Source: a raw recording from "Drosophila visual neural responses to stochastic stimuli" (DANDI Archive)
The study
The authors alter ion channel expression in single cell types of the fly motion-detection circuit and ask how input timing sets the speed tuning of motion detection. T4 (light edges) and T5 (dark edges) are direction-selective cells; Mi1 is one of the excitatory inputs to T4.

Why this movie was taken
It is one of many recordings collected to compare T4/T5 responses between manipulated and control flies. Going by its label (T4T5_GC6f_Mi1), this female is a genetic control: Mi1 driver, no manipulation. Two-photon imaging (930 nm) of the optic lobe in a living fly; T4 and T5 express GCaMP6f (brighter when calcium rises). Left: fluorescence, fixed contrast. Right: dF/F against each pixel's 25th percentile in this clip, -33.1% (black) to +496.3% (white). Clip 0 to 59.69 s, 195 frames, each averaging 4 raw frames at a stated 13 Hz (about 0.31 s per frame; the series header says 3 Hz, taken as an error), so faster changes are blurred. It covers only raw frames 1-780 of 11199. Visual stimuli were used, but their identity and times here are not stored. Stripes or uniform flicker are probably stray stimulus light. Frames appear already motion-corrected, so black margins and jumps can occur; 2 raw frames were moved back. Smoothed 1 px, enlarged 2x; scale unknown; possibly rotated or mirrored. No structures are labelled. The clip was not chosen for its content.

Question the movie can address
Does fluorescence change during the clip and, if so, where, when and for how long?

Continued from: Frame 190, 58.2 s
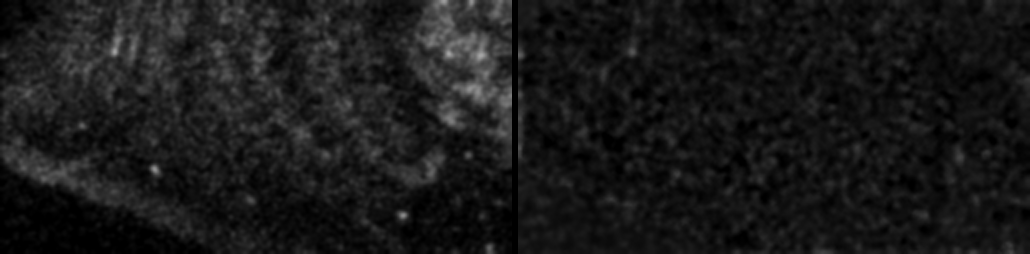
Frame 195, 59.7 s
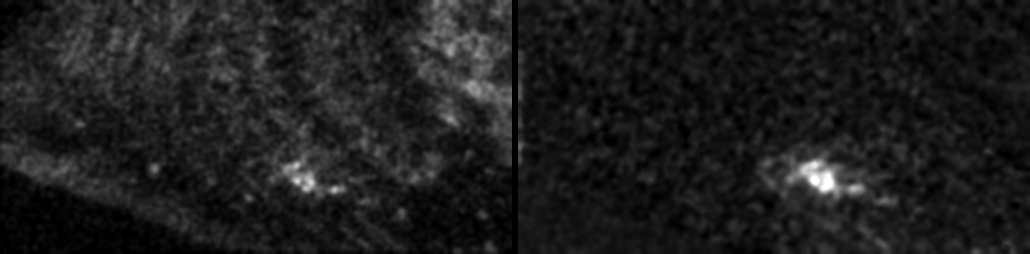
T4/T5 neurons begin a fifth bout, and the clip ends while it is still building. They remain at rest until 58.8 s; at 59.1 s a small curved focus lights up near the neuropil margin. By 59.4 s that bead is brighter and two neighbours farther in have joined it, forming a chain. By 59.7 s both outer beads have dimmed, while the innermost site has become an intense terminal-like cluster reaching the top of the display range. Individual beads rise and fall in place, so calcium entry passes between neighbouring compartments; tissue is not simply sliding.

The margin-to-interior order resembles bouts one and two and opposes three and four, and these terminals lie in the strip used by the first two. The even background light is climbing, so a light edge moving as in the first bout is probably driving T4 again. The active terminals match the first bout better than the second. Faint oblique fibres beside the cluster may be their axons, but the band shows no clear response yet. The weak streak in the parallel processes at 58.2 s vanished by 58.5 s, so it was probably not early recruitment.

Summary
T4 and T5 neurons compare the timing of visual inputs across neighbouring points, then signal motion direction to the lobula plate; GCaMP6f reports their calcium. In this control fly they rested until about 10 s, then were active in five local bouts. Bout one (10.5 to about 18.5 s) passed from the neuropil margin inward and recruited the oblique band, hooked process and parallel processes, probably T4 dendrites and fibres. Bout two (about 23 to 26.5 s) ran inward through the same terminals, but its inputs were oblique fibres and a patch at the tissue's far side. Bout three (32.0 to about 36 s) used the first bout's inputs and ran outward through a neighbouring strip of terminals. Bout four (44.9 to about 47.4 s) ran outward in that strip with the second bout's inputs. Bout five (from 59.1 s) ran inward and was cut off. Faint background light rose with bouts one, three and five and fell with two and four. Light and dark edges moving in two opposite directions explain this pattern; assigning the two input sets to T4 and T5 is an inference.

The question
Yes, fluorescence changes, and the movie answers where, when and for how long well for the large events. Rest at 0.0 s contrasts with the cluster, oblique band and thin processes at 13.2 s, parallel processes and deep clusters at 32.9 s, swellings nearer the margin at 34.5 s, the far-side patch at 45.8 s and a new cluster at 59.7 s. Single sites were active for roughly 0.3 to 2 s, with a few lasting longer, and whole bouts for about 2.5 to 8 s. Steady landmarks exclude sideways movement as the main cause; small focal shifts confuse some faint fibres. Slow, uniform plateaus in dF/F (about 13 to 22 s and 37 to 45 s) are stray light, not calcium. Averaging blurs faster kinetics. Three other control flies were active in the same windows for bouts one to four, so spontaneous waves are unlikely. The exact edge directions and any effect of manipulating Mi1 cannot be judged.

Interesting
First, terminals sorted by travel direction. Inward bouts (one, two, five) used one strip and outward bouts (three, four) its neighbour, with almost no overlap, while the input side stayed in register between bouts one and three. In other work each lobula plate layer serves one motion direction and neighbouring layers can hold opposite ones (PMC7069908), so these are probably two such layers. I am fairly confident; the stored stimulus record would settle it.

Second, inputs sorted by contrast. The band and hooked process answered when the screen brightened, the far-side patch and oblique fibres when it dimmed. T4 receives input in the innermost medulla layer and T5 in the first lobula layer (PMC6797552), so these may be those layers. Confidence is moderate, because the band's middle stretch responded in bout two and again at 37 s. Labelling T4 alone would test it.

Third, the wedge, brightest at rest, rose by under 20% dF/F in any bout, against several hundred percent in single terminals. It lies across the neuropil from the incoming fibres, where the lobula plate cortex would be, so it may be T4/T5 cell bodies, which could respond weakly. Scattered light from active neighbours could also cause the small rise; a nuclear marker would help.

